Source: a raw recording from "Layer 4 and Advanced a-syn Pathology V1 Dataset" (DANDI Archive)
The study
Alpha-synuclein preformed fibrils, which seed Lewy-like aggregates, were injected into mouse primary visual cortex (V1), and neuronal calcium was imaged there in vivo months later. The collection covers layer 4 (Scnn1a-Cre:GCaMP8s mice, 3-6 months after injection) and advanced pathology (Thy1-jRGECO1a mice, 11-13 months).

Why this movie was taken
It is one of many runs made to follow V1 activity. This is a live Scnn1a-Cre:GCaMP8s mouse, 4 months after injection; the file does not say whether it got fibrils or was a control. The run is labelled DG, read as drifting gratings; stimulus times are not stored. Two-photon imaging of GCaMP8s, targeted mainly to layer 4 excitatory neurons; it brightens when they fire and does not label aggregates. Left: fluorescence, fixed contrast. Right: same field, dF/F against each pixel's 30th percentile in this clip, black 0% to white +74%; fine speckle is noise, embossed edges are tissue motion. Imaged at 10 Hz, 4 raw frames averaged per movie frame (0.4 s); 150 frames, 0-59.6 s, an excerpt (raw frames 850-1449 of 1500). Frames rigidly aligned; bleaching not corrected. Scale not recorded; the picture may be rotated or mirrored.

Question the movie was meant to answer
Which labelled V1 cells, if any, change in calcium signal during the run, when, and how are any changes distributed across the field? Nobody chose this clip for what it shows, so it may be uneventful.

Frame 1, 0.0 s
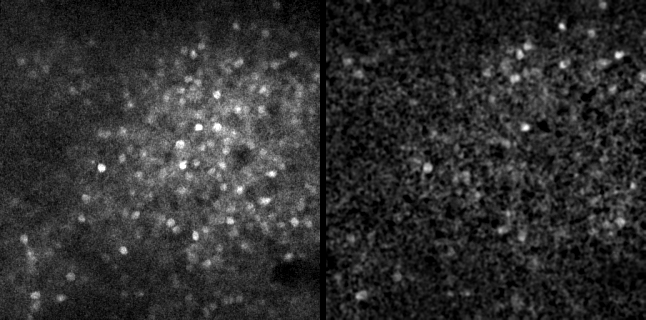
Layer 4 excitatory neurons are V1's main thalamic input stage: lateral geniculate axons drive them through glutamatergic synapses, they excite one another and pass activity chiefly to layer 2/3, and local inhibitory cells, not targeted by Scnn1a-Cre, limit their firing. Each spike opens voltage-gated calcium channels, and GCaMP8s binds the incoming calcium and brightens within tens of milliseconds, fading over several hundred, so a 0.4 s frame blends neighbouring spikes. In mouse V1, cells preferring different orientations are intermixed, so gratings would be expected to recruit scattered cells. The run probes such responses four months after injection; alpha-synuclein aggregates could disturb synapses or excitability, but neither treatment nor aggregates can be read from this image.

At this moment the network is sparsely active. Compact somata sit in a diffuse glow, probably dendrites, axons and out-of-focus cells, densest in one part of the field; the dark gaps are probably blood vessels. About a dozen or so scattered cells stand above their own baselines, including one strongly raised soma within the dense cluster, while most are near baseline. Several somata bright in raw fluorescence show little dF/F, so their brightness probably reflects indicator level or resting calcium more than a current burst. A single frame cannot tell visual drive from spontaneous firing.

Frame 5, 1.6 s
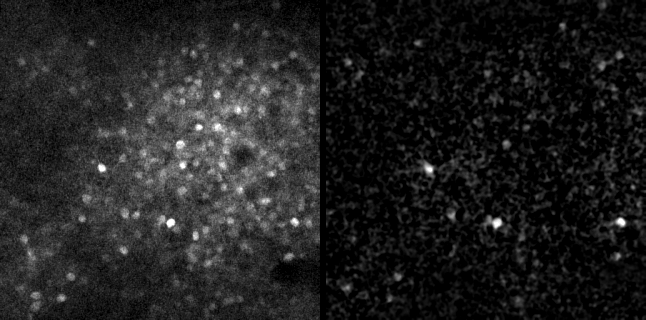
Activity passes from one small set of layer 4 neurons to another, rather than the whole population rising together. The soma within the dense cluster that was strongly active at the start fades over the first second or so to near baseline, as expected when spiking stops and calcium is pumped out. Meanwhile a cell at the cluster's lower margin switches on by 0.4 s, peaks near 0.8 s and is still clearly raised at 1.6 s. Its early signal forms a ring, probably calcium rising in cytoplasm around a nucleus that largely excludes GCaMP8s. A distant cell near the field's edge climbs more gradually and stays high, suggesting repeated spikes, and an isolated cell beside the cluster is strongest at the end.

The diffuse dF/F flickers, then falls by 1.6 s, perhaps reflecting less shared activity in dendrites and axons, though a small focus shift could contribute. Scattered cells with different timing would fit mixed orientation preferences, but equally spontaneous firing.

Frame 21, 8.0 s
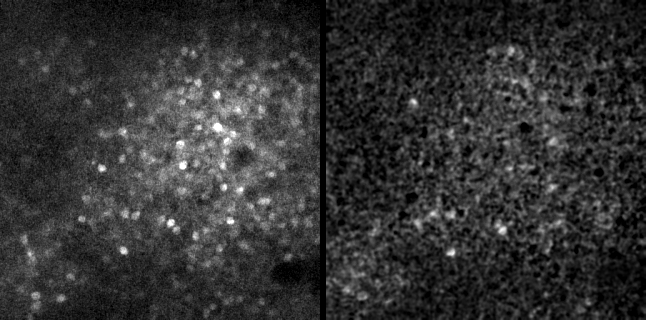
Active layer 4 cells keep replacing one another. The cell at the cluster's lower margin stays strongly raised through 4.8 s before declining, which suggests continued spiking because GCaMP8s should fade within about a second of the last burst. The distant edge cell is down to about a third of its peak by 2.8 s but reaches baseline only near 4.4 s, while the isolated cell beside the cluster fades from 3.6 s to baseline by 6.0 s. The strongest new burst is in a margin cell a little farther along: briefly active near 0.8 s, it switches on again at 4.8 s, peaks at 5.2-5.6 s and is still raised at 8.0 s. An immediate neighbour of the long-active cell and a soma within the cluster are also raised by 5.6-6.0 s; the last has largely faded by 6.8 s. Such partial overlap could reflect differing visual preferences or spontaneous recurrent activity.

The diffuse signal bottoms at 2.0-2.8 s, returns weakly at 3.2-4.0 s, ebbs, then rises across most of the field from 7.2 s to a peak at 8.0 s, with few strong somatic bursts. Shared input to dendrites and axons, perhaps linked to vision or arousal, could do this. The darkest somata at the peak were already below their clip baseline beforehand and stand out because their surroundings brightened; a few others dim briefly, so a slight focus shift may add a little.

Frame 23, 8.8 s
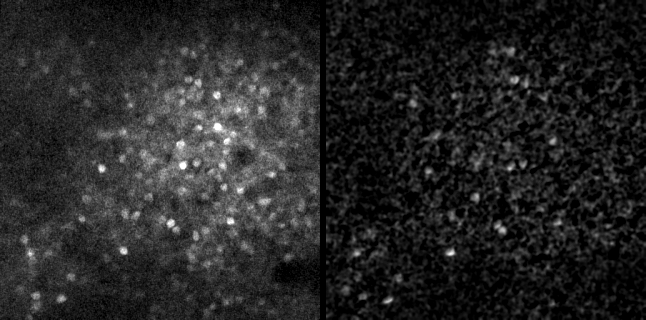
Layer 4 shifts from a broad, weak rise to activity in discrete cells. The diffuse signal drops sharply by 8.4 s and further by 8.8 s, while two adjacent somata in the upper part of the dense cluster switch on at 8.4 s and begin to fade by 8.8 s, consistent with a brief burst in each. Two close neighbours near the cluster's centre also rise at 8.4 s and persist, and two more separate somata appear only at 8.8 s. A pair at the lower margin stays raised throughout, probably from continued spiking, and a few distant corner cells are active too. Neighbours rising together could share thalamic or recurrent input, but a 0.4 s frame cannot show who fired first.

The somata that looked dark at 8.0 s do not brighten as the glow falls; they stay below their clip baseline and simply stand out less against a darker field. They therefore give no evidence that the rise was a focus shift, and the new bursts are unlikely to be refocusing. A grating response remains unproven.

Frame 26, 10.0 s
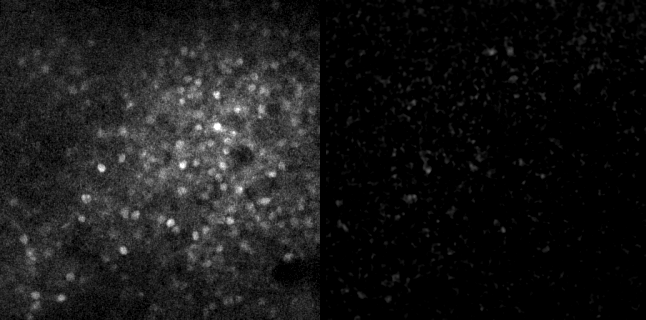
Layer 4 falls into a quiet phase as the bursts seen at 8.8 s end nearly together. The central pair in the cluster and several distant corner cells stay raised at 9.2 s, when one more cluster soma appears briefly. By 9.6 s almost all have faded close to baseline, a fall within about 0.4 s that fits GCaMP8s decay once spiking stops and calcium is cleared. The lower-margin pair goes last, leaving only a faint trace at 10.0 s.

The diffuse signal also drops, mostly by 9.6 s, so dendrites and axons probably receive less shared input. This could follow a grating's end, local inhibition or a spontaneous lull. Many somata remain sharp in raw fluorescence, so the plane is not lost, but a small focus shift could exaggerate the field-wide fall. One soma beside the cluster instead brightens in raw fluorescence by 10.0 s with only weak dF/F, so a new burst there is uncertain.

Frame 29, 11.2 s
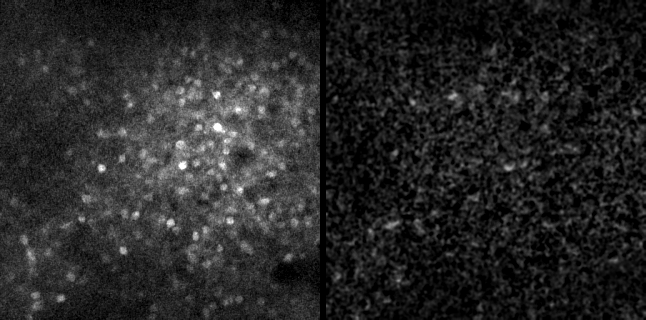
Layer 4 stays quiet at the level of single cells, while a weak, field-wide signal builds from 10.4 s to its highest at 11.2 s. No soma shows a rise like the bursts near 8.8 s. Two somata beside the dense cluster are modestly raised at 10.4 s, one as a ring that suggests a small cytoplasmic calcium rise. The ring weakens by 10.8 s and both are near baseline by 11.2 s, as a few spikes that soon stop would produce. A soma at the cluster's upper margin takes over at 10.8 s and persists.

The diffuse rise could be returning synaptic drive in dendrites and axons; it begins about 4 s after the one that led to the 8.0 s peak. The two outlying somata lose raw brightness as the glow grows, but the end of their own small bursts explains that without a change of focus. A bright cluster soma gains signal along one edge only, which fits slight tissue movement better than a burst. The elongated signal near the lower margin may be a neurite becoming active or moving into the plane.

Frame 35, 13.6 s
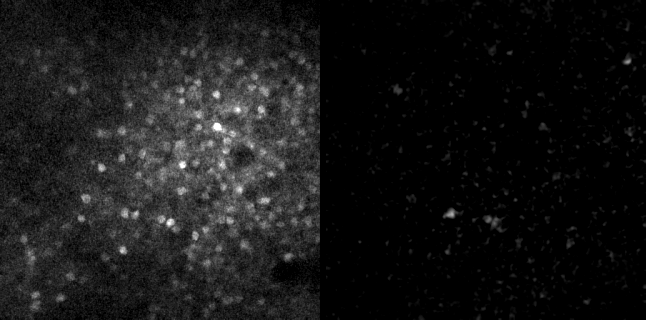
Layer 4 returns to short, staggered bursts in a few cells while the field-wide signal ebbs. The diffuse signal peaks at 11.6 s, above its 11.2 s level, when a soma in the dense cluster fires a burst; that cell is much weaker by 12.0 s, leaving only a faint residue. A lower-margin soma then peaks at 12.0 s and drops by 12.4 s, a single-burst time course. At 12.8 s its close neighbour is raised, along with a second soma farther along the margin; the latter peaks at 13.2 s, together with a distant edge cell, and both are fading at 13.6 s. This hand-over among nearby cells could reflect recurrent excitation, but shared input with different thresholds would look the same.

The diffuse signal falls sharply by 12.4 s and is almost gone at 13.6 s. The cluster soma that looks darkest at the 11.6 s peak is also below its baseline in the lulls on either side, so it does not show a loss of focus. A shared change in synaptic drive remains the simpler reading, though a slight focus shift could still affect single cells.

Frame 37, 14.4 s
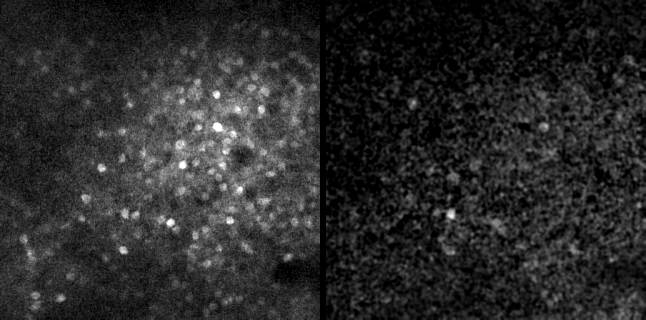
Layer 4 swings back into a broad, weak rise after a quiet moment. The diffuse signal is nearly absent at 13.6 s, barely up at 14.0 s, then spreads across the field within about 0.4 s, strongest in and below the dense cluster. Such a fast, shared change could be common synaptic drive reaching dendrites and axons. A soma just left of the brightest cluster cell looks dark against it, but that cell has been below its own clip baseline for many seconds, in lulls as well as rises, so it does not point to a focus shift. One lower-margin cell brightens in raw fluorescence without a clear dF/F burst.

One lower-margin soma, already active at 13.6 s, weakens at 14.0 s and is strongest at 14.4 s, suggesting renewed spiking. The others along the margin stay weak and the distant edge cell fades, as expected when bursts end.

Field-wide rises have now begun near 3.2, 7.2, 11.2 and 14.4 s, so they recur about every 4 s. That regularity would fit a repeating stimulus, although an internal rhythm could also produce it; without stimulus times they cannot be separated.

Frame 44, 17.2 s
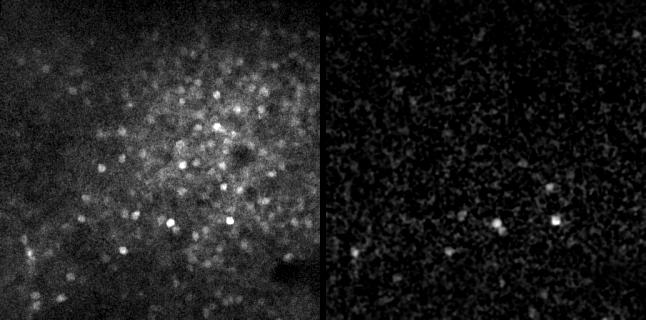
Layer 4 activity concentrates into a few neighbouring cells as the field-wide signal drains away. That diffuse signal peaks at 14.8 s and, after a dip, equally at 15.6 s, then ebbs and is nearly gone by 17.2 s, while the lower-margin soma active at 14.4 s loses its calcium signal by 16.0 s. In a touching pair at the lower margin, one cell is bright by 16.0 s and strongest around 16.4 s; its partner rises to match it at 16.8 s and outlasts it at 17.2 s. Nearby, one soma builds from 16.0 s, peaks at 16.8 s and fades, while another, weakly raised earlier, climbs to its highest at 17.2 s. Such multi-frame climbs suggest repeated spikes rather than one brief burst.

These bursts grow as the diffuse signal falls, so somatic firing here does not simply follow the shared signal. Recurrent excitation could link the cells, but so could common thalamic input; a distant edge cell, raised from 16.4 s, shows the activity is not purely local. A slight focus shift is unlikely to produce these staggered rises.

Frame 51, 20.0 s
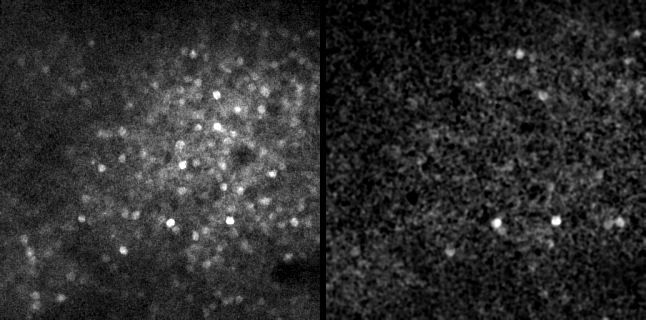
Layer 4 combines sustained firing in a few lower-margin cells with another weak, field-wide rise. One cell of the touching pair stays raised throughout, dipping at 17.6 and 18.8 s and strongest around 19.6 s, so it probably keeps spiking at a varying rate. Its bright neighbour along the margin is strong through 18.4 s, down to about half by 19.2 s and back at full strength at 20.0 s, which suggests two bouts of firing. A third cell farther along switches on at 18.0-18.4 s and stays high through 19.6 s; it is weaker at 20.0 s, as the cell beside it rises. The distant edge cell fades by 18.0 s, while two upper-cluster somata build to 20.0 s.

The diffuse signal bottoms at 17.6 s, returns at 18.0 s and persists, beginning 3.6 s after the previous onset and so keeping to the roughly 4 s spacing. This recurrence could reflect stimulus timing or an internal rhythm. A soma beside the cluster dims in raw fluorescence, so slight focus movement may affect single cells, but the margin cells' separate timing argues against focus explaining their bursts.

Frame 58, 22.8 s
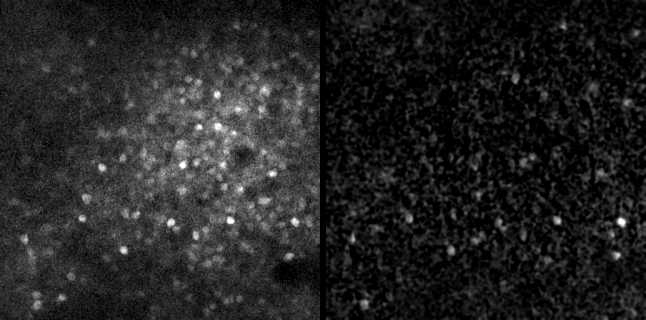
Layer 4 produces a brief group of upper-cluster bursts, then quiets while two lower-margin cells keep firing. At 20.4 s a soma in the upper cluster switches on abruptly, along with a nearby one and a few distant cells. The nearby cell is already fading at 20.8 s, but the first stays strong and dims gradually, with a clear trace left at 22.8 s. That is slower than GCaMP8s decay after a single spike, so a large burst with tapering spiking is likely. Faint linear signals beside the upper cluster at 20.4-20.8 s may be active neurites.

Along the lower margin, the touching-pair cell weakens steadily to about half by 21.6 s and is faint by 22.8 s, the middle cell stays strong until about 22.4 s before weakening, and the farther cell that had dipped at 20.0 s recovers and stays high, probably through repeated spikes.

The diffuse signal is locally strongest beside the upper cluster at 20.4 s, which favours some regional neuropil activity over focus alone. It then evens out, rises slightly to 21.6 s and falls to 22.8 s, probably with shared input waning. A few outlying somata are modestly raised by then.

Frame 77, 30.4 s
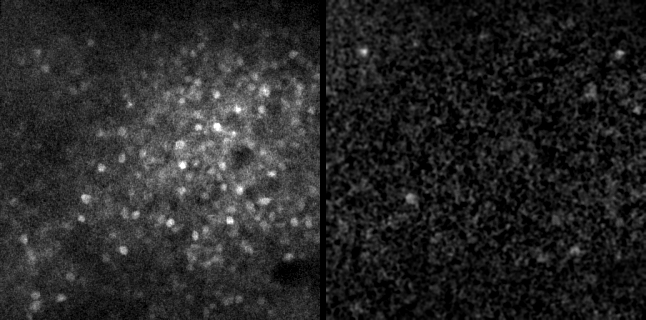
Layer 4 moves its activity from the lower margin to the cluster's upper side and distant outlying cells, with field-wide rises and lulls in between. At 24.0 s the strongly active margin cell is joined by its neighbour. Both weaken by 25.2 s, but the first bursts again at 25.6 s and, more weakly, at 28.4 s. The middle margin cell, quiet at 24.0 s, is strong again from 27.2 s and almost back to baseline by 30.4 s, so it can be re-recruited. An upper-side cell is brightest at 28.0-28.4 s, several neighbours join it at 28.4-28.8 s, and a distant cell is strong at 28.4 s, fades by 29.6 s and is strong again at 30.4 s, which suggests two separate bouts of spiking.

The diffuse signal is high at 24.0 s, nearly absent at 26.8 s, back at 28.0-28.4 s, absent at 29.6 s and moderate at 30.4 s. At 24.0 s it is even across the field, but by 25.2 s it lies mainly in the lower half and at 28.0 s more on the cluster's side, which could mean regional neuropil drive. Discrete cells remain active during lulls, so their firing is partly independent of it. Two somata near the lower margin are raised together near 23.6 s and again near 27.6-28.0 s, with the larger field-wide rises, as a repeating drive about 4 s apart would predict.

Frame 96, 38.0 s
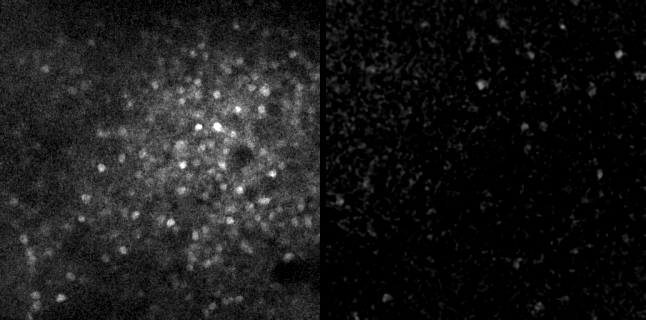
Layer 4 passes activity between small groups of cells, with a deep lull between two active spells. A soma on the cluster's upper side is strong at 31.6-32.4 s and weaker at 32.8 s, when a lower-margin cell and a distant cell, the brightest of this interval, are raised. By 34.4 s the distant cell is nearly silent, while the margin cell keeps a weak signal to 35.6 s, probably from tapering spikes.

At 35.6 s three close neighbours inside the cluster are raised together, with faint linear signal beside them that may be neurites. Two of them largely fade by 36.8 s, but the third stays raised to 37.6 s. Several upper-side cells, some close together, switch on at 36.0-36.4 s and take over. Recurrent excitation or shared input could group them. A distant edge cell weakens in the lull, jumps to its strongest at 36.4 s and then declines, suggesting renewed spiking.

The diffuse signal almost vanishes at 34.4-34.8 s, peaks at 36.0 s, then at 38.0 s survives mainly outside the dense cluster. Synaptic drive may be waning unevenly, though tilted focus movement could produce the same pattern.

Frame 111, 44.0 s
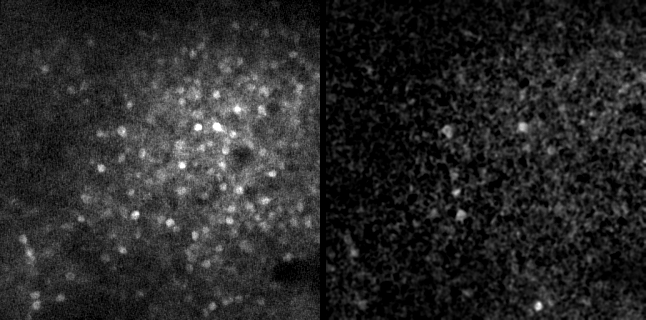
Layer 4 goes from a broad rise through a deep lull and into a second rise, now strongest across the dense cluster. An upper-side soma stays active from 38.0 to 40.0 s and is fading at 40.8 s, as expected when spiking tapers off. A bright cluster soma, the one that stayed raised after 35.6 s, is moderately active at 39.2-40.0 s, still weakly raised in the lull at 42.0 s and strongest at 43.6-44.0 s, suggesting repeated bursts. In the lull an outlying cell is also raised, so some firing continues without shared drive.

The diffuse signal nearly vanishes by 42.0 s, is back by 43.2 s and is stronger at 44.0 s. From 43.6 s scattered somata along the cluster's sparser flank and a distant cell near the field's edge rise together. Common synaptic drive, thalamic or recurrent, could recruit them. Two upper-cluster somata are about 10% below baseline at 44.0 s, one of which was below it already, and several outlying ones lose raw brightness, so a slight, uneven focus shift may contribute to individual cells but does not account for the whole pattern.

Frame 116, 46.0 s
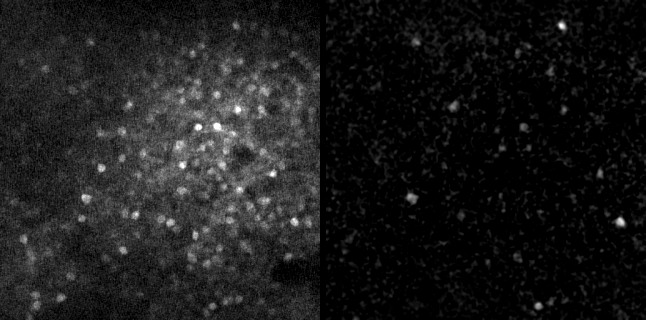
Layer 4 moves from a shared, field-wide rise to firing in a few widely separated cells. The sparser-flank somata raised at 44.0 s mostly fade by 44.4 s, though one lasts through that frame before weakening, while the distant edge cell peaks at 44.4 s and declines gradually, still at more than half its peak at 46.0 s. That tail far outlasts a single GCaMP8s transient, so its spiking probably tapers; small neighbours beside it are briefly raised around 45.2 s.

Three new cells, one on the sparser flank, one near the upper edge and one beyond the cluster near the opposite edge, emerge at 45.2 s and stay active to 46.0 s, the latter two strengthening sharply by 45.6 s. Their near-synchrony across the field would fit shared thalamic input or a common stimulus preference, but could be chance.

The diffuse signal stays high at 44.4 s although the two dimmed upper-cluster somata have recovered, which favours some real neuropil drive beyond focus movement. It then falls unevenly, rebounds slightly at 45.6 s and is nearly gone by 46.0 s.

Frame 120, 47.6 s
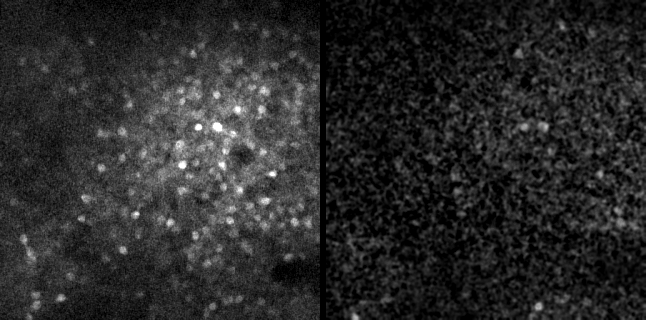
Layer 4 hands activity from the three widely separated cells to a pair of neighbours inside the dense cluster, as another field-wide rise builds. The flank cell fades first, almost to baseline by 47.2 s, while the other two decline more slowly and leave only faint signal at 47.6 s; such tails probably reflect tapering spikes rather than one burst.

Within the cluster, a soma weakly raised at 46.0 s is clearly raised by 46.8 s, and its neighbour joins at 47.2 s; both persist. Recurrent excitation or shared input could link them, though the neighbour's signal begins along one edge, so slight movement may contribute.

The diffuse signal is lowest at 46.4 s, returns on the cluster's upper side at 46.8 s and covers the field by 47.6 s. This gradual spread could be regional synaptic drive becoming shared. Some outlying somata lose raw brightness, but somata as a group keep their contrast against their surroundings, so a focus shift is at most a small part of it.

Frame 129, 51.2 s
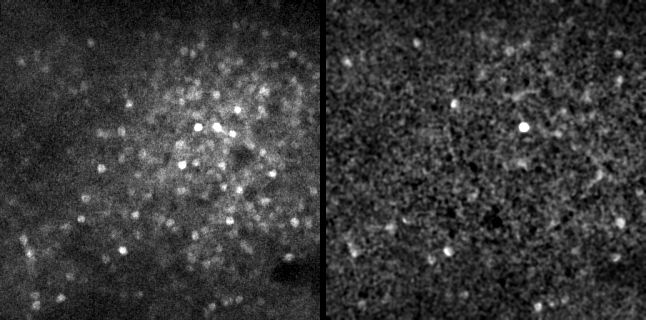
Layer 4 concentrates sustained activity in one cluster soma, which keeps signalling through a deep lull, before a much wider recruitment at 51.2 s. Of the pair active at 47.6 s, one cell jumps to a strong signal by 48.8 s while its partner fades. The strong cell dips around 50.0 s, recovers at 50.4 s and is at the top of the displayed range by 50.8 s. Because GCaMP8s would fade within about a second, this suggests repeated spiking at a varying rate. The pair's divergence argues against shared input or movement alone setting their activity. A lower-margin cell also stays raised from 48.8 s, and a weaker soma near the strong one appears from 49.6 s.

The diffuse signal collapses by 49.6 s, begins returning at 50.4 s and doubles to its highest level of the movie so far at 51.2 s, about 19% above baseline and nearly even across the field. The number of clearly raised somata roughly doubles in that one frame; one on the sparser flank was already building from 50.0 s. Strong shared synaptic drive could recruit them. Linear neurite-like signals also appear, but most somata keep their contrast, so neurites becoming active is at least as likely as a focus shift.

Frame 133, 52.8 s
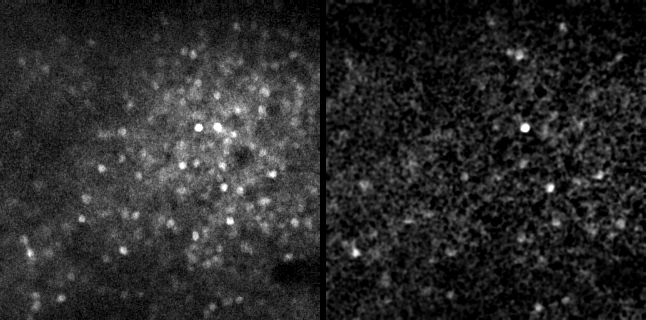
Layer 4 keeps one cluster soma strongly active while its other active cells change over as the shared signal drains. The sustained soma stays high in every frame, so it probably keeps spiking. A sparser-flank cell raised at 51.2 s fades by 52.4 s, and an outlying lower cell is weak by 52.8 s, as expected when firing slows or stops. Two other flank cells are strongest at 52.0 s; one is gone and the other weak by 52.4 s, which suggests brief bursts.

A distant corner cell strengthens further at 52.4 s and stays high, and a soma in the lower part of the cluster is weaker at 52.4 s and strong at 52.8 s. An upper-edge pair shifts its activity from one member to the other. These rises against a falling background favour real spiking in separate cells, and about twenty somata remain raised as the glow fades.

The diffuse signal falls from its 51.2 s peak, most sharply between 52.4 and 52.8 s, probably with waning synaptic drive; a below-baseline cluster spot recovers at the same time, so slight refocusing may contribute locally. The sustained soma's bright neighbour shows mainly a crescent, which could be cytoplasmic calcium or slight movement.

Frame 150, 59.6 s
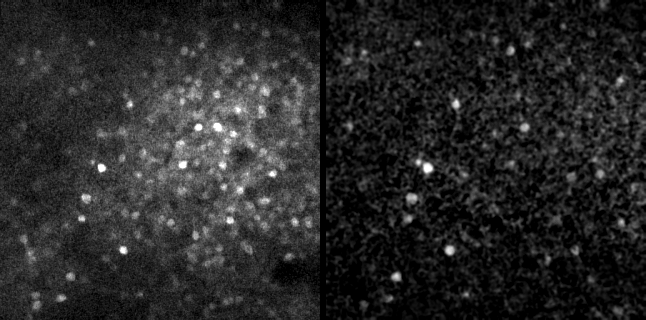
Layer 4 now has its broadest activity of the minute, with emphasis shifting from the dense cluster to cells along its sparser flank. About 15 to 25 somata are clearly raised in most frames, against roughly 5 to 10 before 50 s. The cluster soma that was already strong at 48.8 s stays strong to about 58.4 s, then drops over the next second to a moderate level, so its spiking is probably tapering off after nearly 10 s. The lower-cluster soma and the distant corner cell active at 52.8 s are nearly gone by 55.2 s.

Two flank cells are strong by 55.2 s; one weakens after 58 s and the other stays strong to the end. Another is raised by 58.4 s and strongest at 59.6 s, while an upper-edge cell is active from 56.0 s. Their staggered, seconds-long signals suggest repeated spiking. Far more cells gain than lose a large signal, which favours recruitment over slow focus drift.

The diffuse signal is low at 54.0 and 57.2 s and raised around 55.2-56.0 and 58.0-58.4 s. Over the whole minute it shows a period of 4.0 s, and a few cells near the lower margin and flank repeatedly rise in step with it, so a repeating stimulus probably drives part of this activity. Flank cells stay active in the 57.2 s lull, so shared drive alone does not set their firing.

